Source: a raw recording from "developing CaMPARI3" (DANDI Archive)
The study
CaMPARI is a fluorescent calcium sensor that violet light converts permanently from green to red while calcium is high. It also dims reversibly on binding calcium, the opposite sign to GCaMP. CaMPARI1 and candidate variants were expressed in mice with viral vectors and compared by two-photon imaging of the living visual cortex.

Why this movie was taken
To record variant 15 during visual stimulation (type and timing not stored). Mouse phpV15-3 (P60) received a retro-orbital PHP.N-capsid virus. Imaging was at 950 nm, 120 µm deep by the recording's name. Left: fluorescence; active neurons should darken. Right: same area, fall below each pixel's 85th percentile in this clip, in noise units (1 black, 10 white), so a calcium rise should appear white. The clip covers 0 to 59.6 s in 150 frames, each averaging 12 raw frames (about 0.4 s). It is a 172x172 px crop of a 512x512 field, enlarged 2-fold and smoothed in time and space (more on the right). Crop and excerpt were chosen using the authors' traces, so are not a random sample. Scale not recorded; orientation may be rotated or mirrored. No motion or bleaching correction is stated; noise mottle, tissue movement, bleaching, stray light or vessel shadows can show.

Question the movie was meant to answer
Does the fluorescence change during the recording, and if so where, when and in which direction?

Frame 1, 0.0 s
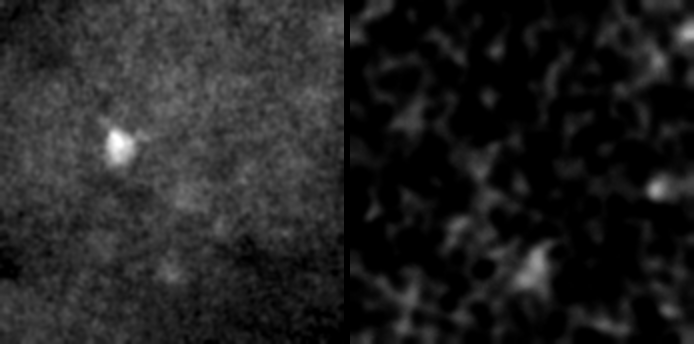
These are neurons of the mouse visual cortex, 120 µm down by the recording's name, so probably upper layer 2/3, made to express CaMPARI variant 15 by a virus that reached the brain through the blood. When a neuron fires, voltage-gated channels admit calcium, which binds the sensor and dims its green form; pumps and exchangers then clear the calcium and brightness returns. Violet light would be needed for the permanent conversion to red, so here the experiment probes only the reversible dimming, and whether it follows activity during visual stimulation.

One neuron dominates, with a compact bright soma and short stubs of what are probably dendrites. Its brightness could mean high expression as much as low calcium. Fainter patches below it may be weakly expressing or out-of-focus somata, set in a diffuse glow probably from labelled neuropil. The darker lower region may lie under a vessel.

At the start the bright neuron sits near its own upper brightness level, with almost no dip in the map, consistent with resting calcium. A moderate dip lies over and beside a faint soma-like patch below, which starts about 12% under its own upper level. Two more lie near the opposite edge, the upper one over a pale body cut off by the corner of the field. These could be local calcium rises, but one frame cannot separate them from noise or tissue movement.

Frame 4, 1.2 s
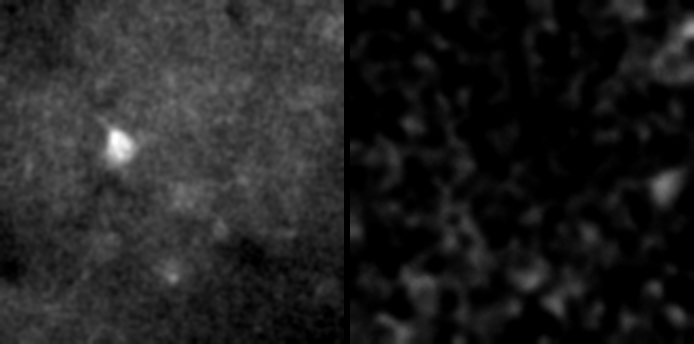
The bright neuron stays at rest: its soma remains near its upper brightness level with almost no dip in the map, so there is no sign of the calcium entry that a burst of spikes would bring. One of its two dendritic stubs grows fainter while the soma holds steady. A small change of focus would probably explain that better than calcium confined to one branch.

The clearest change is beside the faint soma-like patch below, where the dip weakens steadily over 1.2 s as the patch looks slightly brighter. Calcium leaving the sensor as pumps and exchangers clear it could produce this recovery, but the dip was already present at the start, so its onset is unseen, and tissue drift remains possible. Near the far edge, two dips persist, the lower one somewhat broader. Such persistence makes single-frame noise less likely, though the map's time smoothing exaggerates it. Nothing yet looks like a synchronous response to a stimulus.

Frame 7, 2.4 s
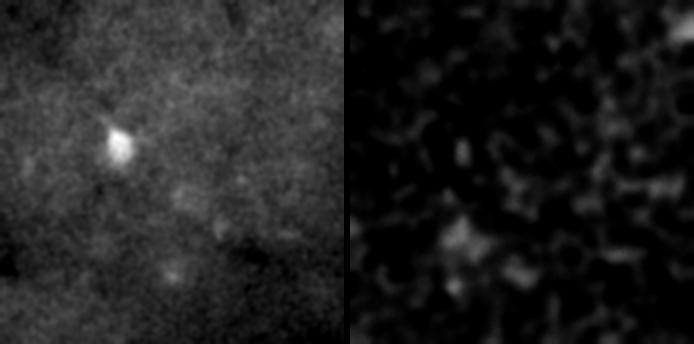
A faint, soma-sized patch below the bright neuron probably gives the best candidate so far for a calcium rise, because this time the onset is visible. The patch sinks into the neuropil glow while a weak, broken dip at the same place fills in from 1.6 s and holds to 2.4 s. Calcium binding to the sensor would dim a cell this way. The dip is still modest, and defocus of a weakly labelled cell could look the same.

The bright neuron's soma shows no dip across its body, only a small one along one edge, as its outline and dendritic stub change slightly. Calcium should dim the whole soma, so slight tissue movement fits better.

The dip by the lower faint patch strengthened again at 1.6 s before easing, which weakens my earlier reading of steady calcium clearance. Of the two far-edge dips, the lower fades and the upper persists. The sites change out of step, with no sign of a shared stimulus response.

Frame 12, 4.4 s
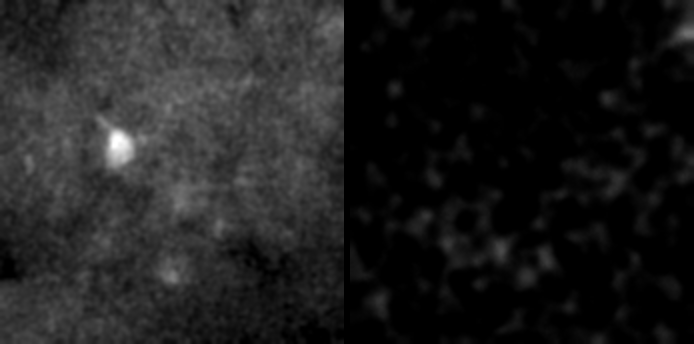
The neurons show no new calcium rise; instead, most of the weak dips fade, so sensor brightness moves back toward its upper level. Beneath the bright neuron, the broad dip holds until about 2.8 s, then shrinks and breaks up, leaving little by 4.4 s. That decline would suit calcium being pumped out and released from the sensor, completing a small transient that began near 1.6 s. The dip at the lower faint soma-like patch lasts longer, to about 3.6 s, before weakening as the patch looks broader.

Scattered dips in the neuropil fade over the same period, however, which weakens a cell-specific reading. A slight focus or brightness change, or a shared fall in neuropil calcium, could also explain it.

The bright neuron's dip stays confined to its margin, curving along the lower edge at 3.6 s before almost vanishing, while its dendritic stub sharpens. This again favours tissue movement over firing. The dip at the upper far edge remains. It lies over a pale, soma-like body cut off by the corner of the field, which has brightened by about 4% since the start but is still well below its upper level. Slowly falling calcium or a slow change of focus could do this.

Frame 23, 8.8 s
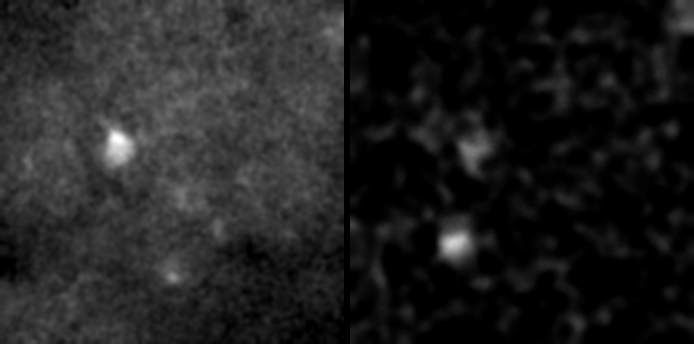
The faint neuron below the bright one probably undergoes a real calcium rise, the clearest so far. Its soma-like patch stands out from the neuropil at 6.0 to 6.4 s, then sinks into it, dimming by about 9%. Over the same place the dip begins weakly near 7.2 s, spreads by 8.0 s, and by 8.8 s becomes strong, compact and soma-sized. Calcium entering through voltage-gated channels during a burst of spikes and binding the sensor would dim the whole cell body this way. The build-up takes over a second, though time smoothing may stretch it. The neuropil as a whole falls by less than 1% and another pale patch nearby barely changes, which argues against field-wide dimming; local defocus remains possible. This probably is the cell suspected at 2.4 s, so it may be repeatedly active.

The bright neuron dims at the same time. Its soma loses about 3%, on both sides and top and bottom, with the strongest dip over one side, while its dendritic stub fades. The lower faint soma also dims, by about 6%. Shared activity could do this, but so could a small depth change that affects some cells more than others. No recovery is visible yet.

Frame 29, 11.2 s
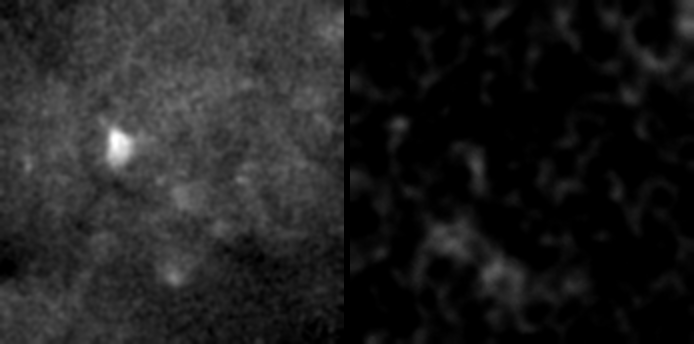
The faint neuron below the bright one is now recovering, so the change seen at 8.8 s has both a rise and a fall, as a calcium transient should. Its dip peaks around 8.8 to 9.2 s and eases to about 10.0 s, then almost stalls until 10.8 s. By 11.2 s the cell has regained only about half of its lost brightness, and the dip is weak and spread out as a faint soma-like patch emerges again from the neuropil. Calcium being pumped out and leaving the sensor would restore brightness over these seconds; the stall could be further spikes or a focus change, and sensor unbinding and time smoothing probably lengthen the decline.

The bright neuron recovers over a similar period, its soma-wide dimming easing steadily until only a strip along one margin is left. The parallel timing allows shared activity, though a shared depth change would also fit.

The lower faint soma regains some brightness to 10.4 s, then a new weak dip appears beside it from 10.8 s. Because that soma blurs while another pale patch sharpens and a small spot fades, a slight focus shift is a strong alternative, and could also contribute to the first cell's late recovery.

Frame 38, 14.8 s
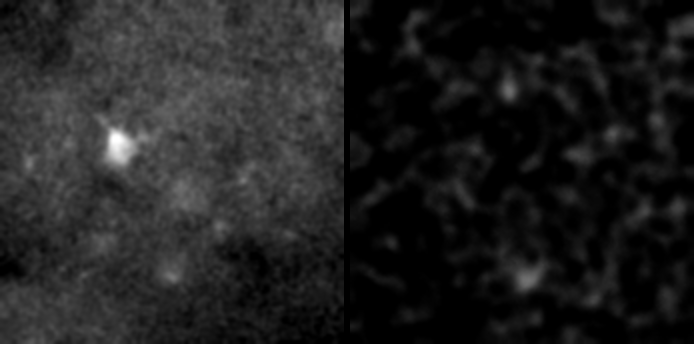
The faint neuron below the bright one completes its recovery. Its residual dip breaks up by 12.4 s and is almost gone by 13.6 s, while its soma-like patch stays visible above the neuropil. This fits calcium returning to rest after the transient that peaked near 9 s, with most sensor calcium-free again. The dip at the lower faint soma first deepens to about 11.6 s, alongside weaker dips in the neuropil and at the far edge, then fades, so it was brief, whether calcium or a focus shift.

From 14.4 s the lower faint soma begins a possible calcium rise of its own. A diffuse dip appears there, then tightens by 14.8 s into a stronger spot largely over the cell as the soma dims by about 8%. Calcium entry during firing would do this, but weak dips also spread through the neuropil at the same time, so a slight focus or brightness change may contribute.

The bright neuron's soma holds a steady level; only its margin dips, and its dendritic stubs sharpen, again suggesting movement.

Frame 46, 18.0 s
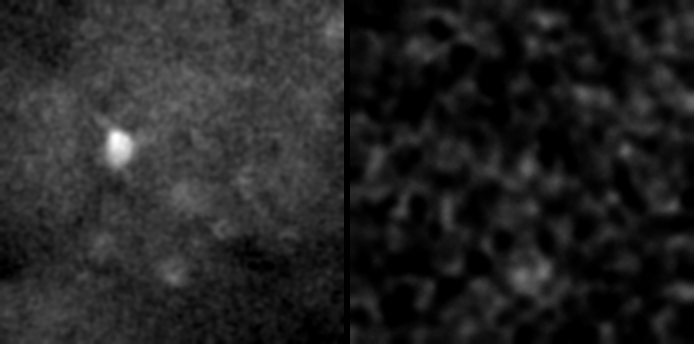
The tissue as a whole now dims slightly, with no single neuron firing clearly. Between 17.6 and 18.0 s, weak dips spread through the neuropil across almost the whole field after a quiet spell near 16.4 s. A shared rise in axonal and dendritic calcium, as a visual stimulus might cause, would do this, but so would a small drop in excitation or a shift in depth. Movement is likely to contribute: a thin process appears beneath the bright neuron around 16 to 16.8 s and then fades, and its upper stub sharpens by 18.0 s.

The lower faint soma's dip did not develop further. It curved into a crescent at 15.2 s and was nearly gone by 16.4 s as the soma sharpened, then returned as a broad, patchy dip while the soma blurred. Focus change therefore now seems at least as likely as the calcium rise suggested at 14.8 s. The faint neuron that peaked near 9 s shows no compact, soma-wide dip, so its earlier transient is not clearly repeated.

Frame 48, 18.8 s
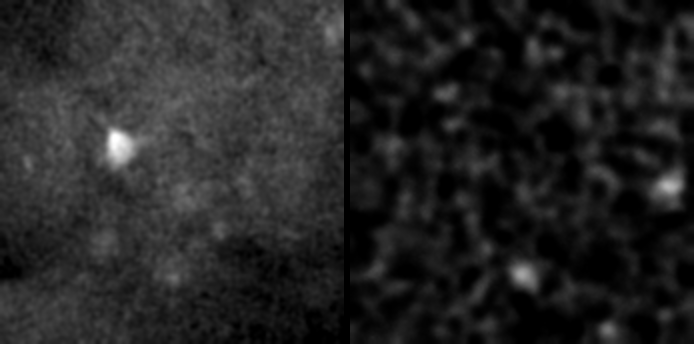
The lower faint soma now probably undergoes a calcium rise. The broad, patchy dip of 18.0 s draws together over the cell by 18.4 s and becomes compact, soma-sized and strong by 18.8 s, while the soma itself dims to about 8% below its level near 17 s. Calcium entering during firing and binding the sensor would darken the cell body this way. The neuropil dims too, reaching its lowest level so far at 18.4 s, but only by about 2%. A uniform field-wide drop therefore cannot explain the much larger local fall, so I now favour calcium somewhat more than at 18.0 s.

A second dip grows just as quickly near the far edge, from a weak one to a strong patch in 0.8 s, with a fall of nearly 10%. No distinct soma is visible there, so it could be a weakly labelled cell or a patch of neuropil. The matching onset suggests shared drive, perhaps the stimulus, but its timing is unknown. In mouse visual cortex, neuropil calcium rises together across at least 200 µm [PMC5519560], so a neuropil signal alongside active cells is plausible.

Movement remains a rival: the bright neuron's outline turns angular, its side stub sharpens, and a small process emerges elsewhere. Its soma dips only about 2%, in step with the neuropil, so it probably stays at rest.

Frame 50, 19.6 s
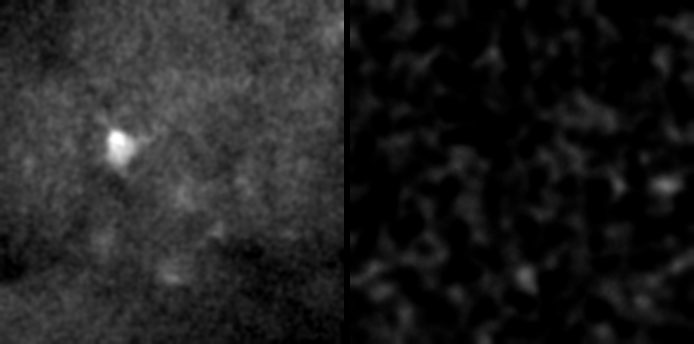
Calcium is probably falling again in the lower faint soma, so the rise suggested at 18.8 s was brief. Its dip weakens at 19.2 s and is a small, dim remnant by 19.6 s, while the soma looks broader and slightly clearer against the neuropil. Pumps and exchangers clearing calcium, followed by its release from the sensor, would restore brightness this way.

The far-edge site recovers later: its dip is still strong at 19.2 s, then drops and flattens by 19.6 s. The two sites therefore began together but decline at different rates, which suits separate local calcium signals better than one shared artefact.

However, weak dips also fade through most of the neuropil, so some of both recoveries may come from a field-wide return of brightness, through falling neuropil calcium, excitation or focus. The bright neuron's soma stays near rest with almost no dip, and its outline rounds as its stubs remain visible, again suggesting slight movement.

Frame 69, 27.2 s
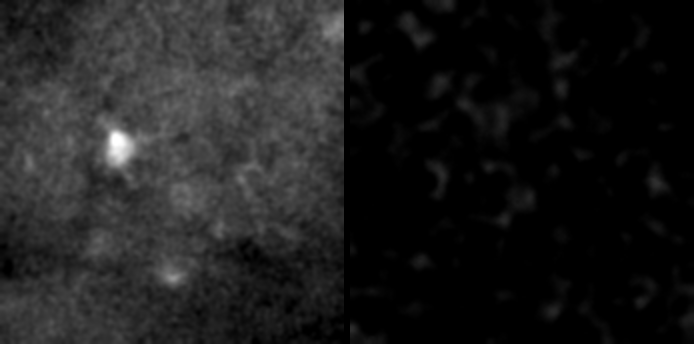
The cortex settles, but the far-edge site dims strongly a second time. First the lower faint soma completes its recovery: its dip is nearly gone by 20.8 s, and the soma is a clear spot at 22.0 s. The far-edge site lags, keeping a weak dip at 20.8 s that has largely gone by 22.0 s. This fits calcium clearance finishing at different rates, although the whole field also brightens.

Around 23.2 s weak dips return across much of the neuropil, a fall of under 2%. Within them the far-edge site loses about 10% by 23.6 s, in the same place and to nearly the same depth as near 18.8 s, then recovers by about 25 s. Repeated dimming of one fixed spot suggests an active cell or patch of neuropil there, though no soma is distinct. The lower faint soma dips more weakly near 24 s.

The pale body at the corner, dim since the start, brightens by about 13% from 18.8 to 22.8 s. Falling calcium could do this, but so could a slow change of focus.

By 27.2 s the field is quiet again and the faint neuron below the bright one has at most a weak, partial dip. A thin branched process appears beyond it, suggesting a slight focus shift. The bright neuron's soma stays at rest.

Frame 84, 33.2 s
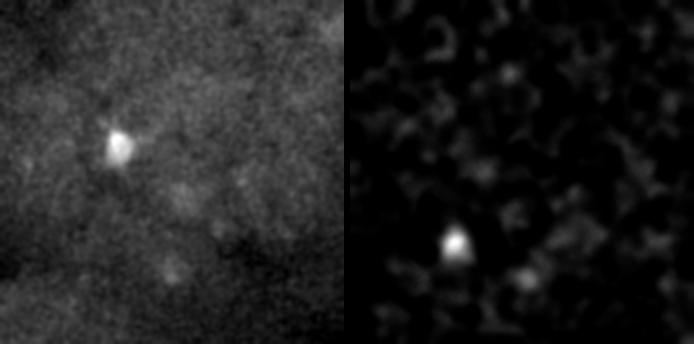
One faint neuron, lying almost directly below the bright one, now shows the strongest and best-isolated candidate calcium rise so far. Its soma-like patch is still visible at 32.0 s with almost no dip, but by 33.2 s it has lost about 13% of its brightness and sunk into the neuropil under a compact, soma-sized dip. A burst of spikes admitting calcium through voltage-gated channels would dim the sensor across the whole cell body this way. This is probably the cell that peaked near 9 s, which would make it repeatedly active, and this time it dims faster.

The onset ends a quiet spell from about 28 to 31 s, when most sensor stayed near its bright, low-calcium level. The lower faint soma also dims, by about 9%, while weaker dips spread through the neuropil, which falls only about 1%. Shared drive, perhaps the stimulus, could produce this, but a small brightness or focus change may add to it. The bright neuron's soma has also slipped by about 3% since 32.0 s, whereas another pale patch nearby is unchanged, so any focus change would have to affect some cells and spare others.

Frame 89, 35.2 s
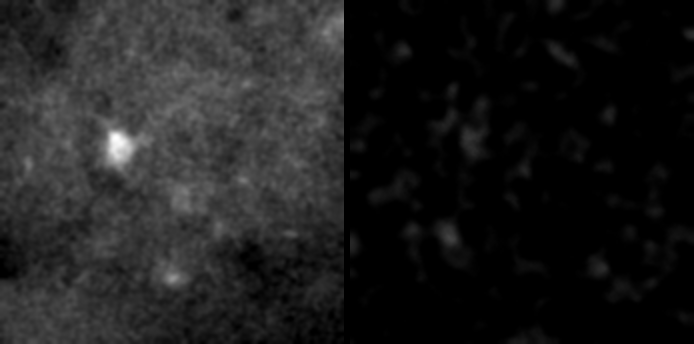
The faint neuron below the bright one is recovering, completing most of a calcium transient. Its dip stays near its peak from 33.2 to 33.6 s, falls quickly to 34.4 s, then shrinks unevenly to a weak remnant by 35.2 s. Half the lost brightness is back in just over a second, about twice as fast as after 9 s, where recovery stalled. Pumps and exchangers clearing calcium, then release from the sensor, would restore brightness this way; a shorter burst could explain the faster return.

The lower faint soma holds its moderate dip to about 34.0 s, then recovers and stands out as a compact spot by 35.2 s. The overlap suggests shared drive, but a sharper focus could add to this brightening. Most neuropil dips have already faded by 34.0 s while both somatic dips persist, so a field-wide brightness change alone cannot explain them.

The bright neuron's soma follows later: it keeps dimming to about 34.8 s, when it is some 4% below its level near 32 s on all sides, and starts to recover by 35.2 s. A small calcium rise lagging the faint cell's is possible. Its dendritic processes also lengthen and shorten in view, so a slight depth change fits as well.

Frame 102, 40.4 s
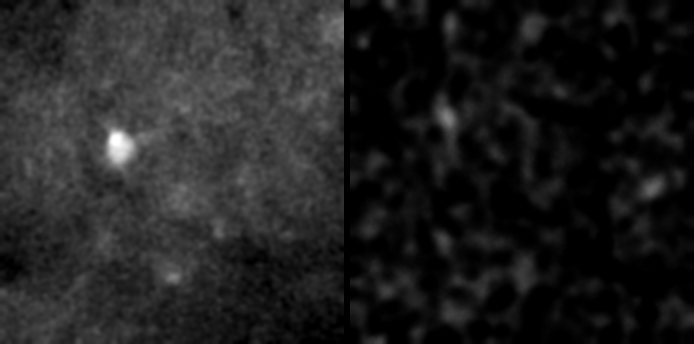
The faint neuron below the bright one finishes recovering: its residual dip is gone by 36.0 s and its soma-like patch stays above the neuropil through about 38.8 s. The cell has therefore gone through rise and return twice, near 9 s and 33 s, which strengthens the case for repeated firing with calcium cleared between bursts. The bright neuron's soma also regains its upper level by about 37 s.

After the near-silent map at 36.0 s, weak, shifting dips build through the neuropil, with one small compact dip near 37.2 s that fades within about two seconds, then spread across most of the field at 40.4 s. Shared calcium entry into axons and dendrites could do this, but a small brightness or depth change fits at least as well. The faint neuron shows only a weak dip within this spread; the lower faint soma has been dimming slowly since about 36 s and carries a somewhat stronger one.

The strongest dip near the bright neuron lies over its upper stub, which fades as its side process lengthens, while the soma stays at rest. Movement explains that better than calcium in one dendrite. A moderate dip returns near the far edge, where the tissue also dimmed near 19 and 24 s. This recurrence suggests a fixed source, though no soma is distinct.

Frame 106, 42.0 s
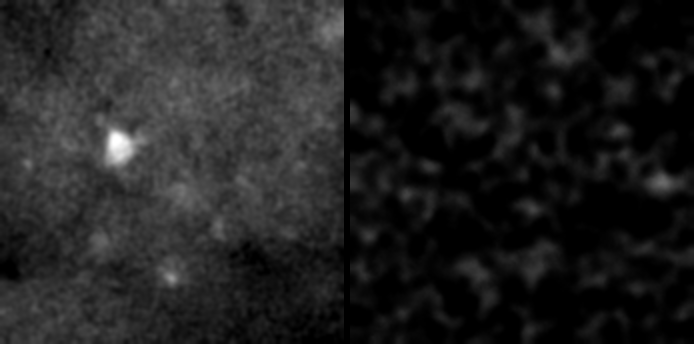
The neurons stay mostly near rest, with no new calcium rise as strong as those near 9 and 33 s. The faint neuron almost directly below the bright one loses its small dip by about 41.2 s, and its soma-like patch stands out more clearly by 42.0 s. Most of its sensor is therefore probably calcium-free, though slightly better focus could also sharpen the cell.

The lower faint soma shows a brief, modest dip, strongest near 40.8 s, that splits and spreads around it as the soma becomes a compact spot. A small calcium rise is possible, but the uneven shape suits a depth shift at least as well.

The dip over the bright neuron's upper stub is gone by 41.6 s, while its soma turns triangular and its side process shortens with almost no dip, again favouring movement. Only the far-edge dip persists throughout, outlasting the shifting neuropil mottle. It may reflect sustained calcium in an unresolved cell or neuropil, but its steadiness also allows a lasting focus change.

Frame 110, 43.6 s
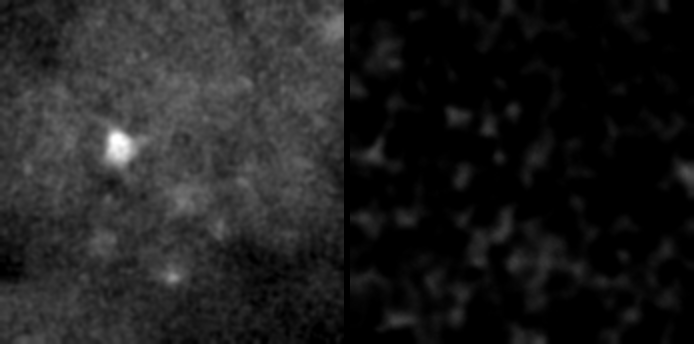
The neurons stay near rest, and the neuropil drifts back toward its bright, low-calcium level. Weak neuropil dips linger until about 42.8 s, then thin out over most of the field by 43.6 s. Falling calcium in axons and dendrites could do this, but with no soma leading, a small return of brightness or depth explains it equally well.

The faint neuron almost directly below the bright one remains visible with little dip over it, so there is no sign of a third transient. The lower faint soma stays a compact spot beside a weak, diffuse dip, too broad and faint to suggest firing.

The far-edge dip weakens and shifts sideways toward the edge after 42.4 s. A single cell's calcium signal should stay in place, so the sustained calcium I allowed at 42.0 s now looks less likely than tissue movement or shifting neuropil signal. The bright neuron's soma shows no dip while a thin process emerges from its upper side, again suggesting slight movement.

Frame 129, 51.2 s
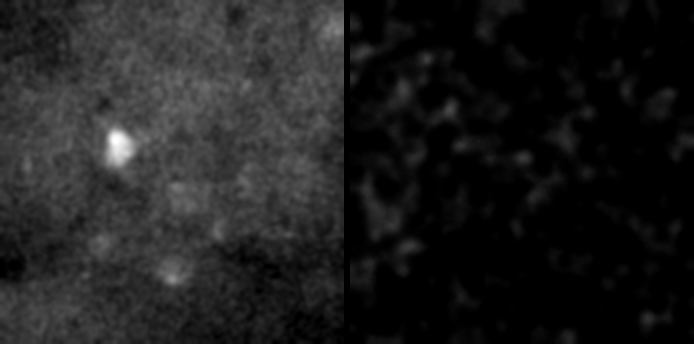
The neurons stay mostly at rest, with no third transient comparable to those near 9 and 33 s. Dips are sparse from about 44.8 to 47.2 s, so most of the sensor is near its bright, calcium-free level. Weak dips then return through the neuropil from 48.8 s without a leading soma, so a small brightness or depth change explains them as well as calcium in axons and dendrites.

The faint neuron almost directly below the bright one brightens to its highest level so far at 47.2 s, then fades by about 8% by 48.8 s under a weak, broken dip, and partly re-emerges by 51.2 s. Measured against its usual level the fall is only about 3%, so a focus shift through the cell explains the brightening and the fade better than a calcium rise. The lower faint soma broadens from a compact spot into a rounder body with almost no dip, probably for the same reason.

The bright neuron's dip appears just above the soma, spreads over most of it as the soma loses about 3 to 4% by 49.6 to 50.0 s, then moves to the fading upper process, while its side process shortens. A small calcium rise could dim the soma, but a dip that travels across the cell fits movement better.

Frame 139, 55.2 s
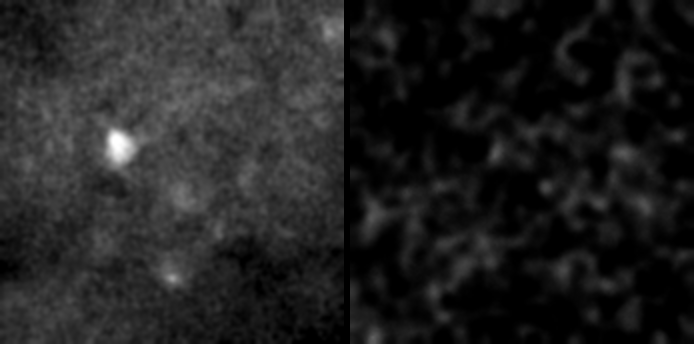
The tissue dims slightly again, with no neuron clearly firing. The neuropil map is quiet near 52.4 s; weak dips then return from 53.2 s and, after a small lull at 54.4 s, cover most of the field by 55.2 s. Calcium entering many axons and dendrites together could do this, but the dips are shallow and shift between frames, so a depth change fits at least as well. A drop in excitation alone fits less well, because the bright neuron's soma brightens by about 2 to 3% from 52.4 to 54.4 s while the neuropil fades.

The faint neuron almost directly below the bright one stays visible to 54.4 s, while a weak dip at its side wanders off it, then sinks into the neuropil by 55.2 s under patchy dips little stronger than their surroundings. That falls short of a third transient. The lower faint soma narrows to a compact spot without a clear dip, probably through focus.

The bright neuron's soma shows no dip. Its side process lengthens at 54.4 s, then shortens as a small dip appears there, again pointing to movement.

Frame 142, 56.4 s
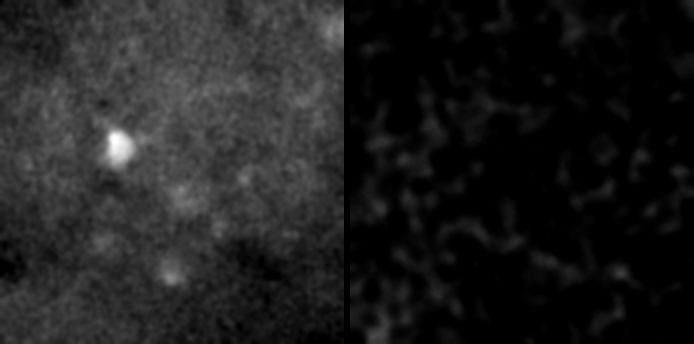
The tissue returns toward its bright, low-calcium level, and no neuron shows a compact, soma-wide rise. Weak neuropil dips hold through 55.6 s, then thin quickly by 56.0 s and are sparse by 56.4 s, lingering mainly along one side of the field. Calcium clearing from axons and dendrites could do this, but the return is broad and takes under a second, with no soma leading it. A small recovery of depth therefore fits at least as well; recovering excitation is less likely, since the bright neuron's soma does not brighten with the field.

The faint neuron almost directly below the bright one is dimmest at 55.6 s and re-emerges from the neuropil by 56.4 s, with only a thin, weak dip curving near its margin. Its dimming near 55.2 s therefore looks like part of the shared dip, not a third transient. The lower faint soma shares the dip briefly at 55.6 s, then broadens from a spot into a rounder body, a small spot elsewhere sharpens, and the bright neuron's upper process reappears, together suggesting a slight focus shift.

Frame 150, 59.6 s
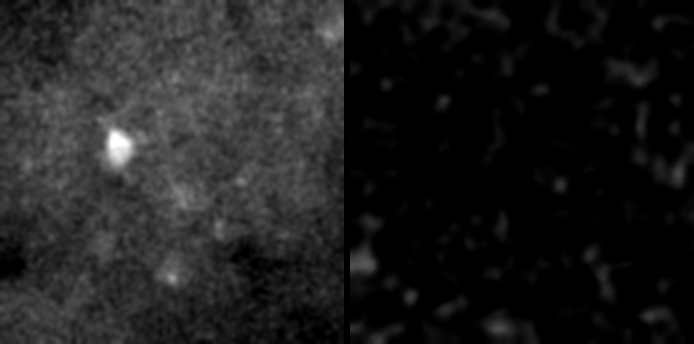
The neurons end the recording near rest, with most sensor bright and probably calcium-free. Weak, shifting neuropil dips persist through about 58.4 s, then clear from the middle of the field by 59.2 s. With no soma leading, a small recovery of excitation or depth explains this as well as falling calcium in axons and dendrites.

The faint neuron almost directly below the bright one and the lower faint soma both show almost no dip by 59.6 s, so neither is detectably firing at the end. The bright neuron's soma dims by about 2% near 57 s, then narrows and brightens to its highest level, again suggesting slight movement. The strongest late dip, at the field's edge, lies over a dark area that may be a vessel shadow, so a small shift of that shadow fits better than calcium.

Across the clip, the best evidence for reversible, calcium-driven dimming remains the faint neuron's two transients near 9 and 33 s, followed by the lower soma's dips near 19 and 33 s and the far-edge site's near 19 and 24 s. Without stimulus times, none can be tied to vision.

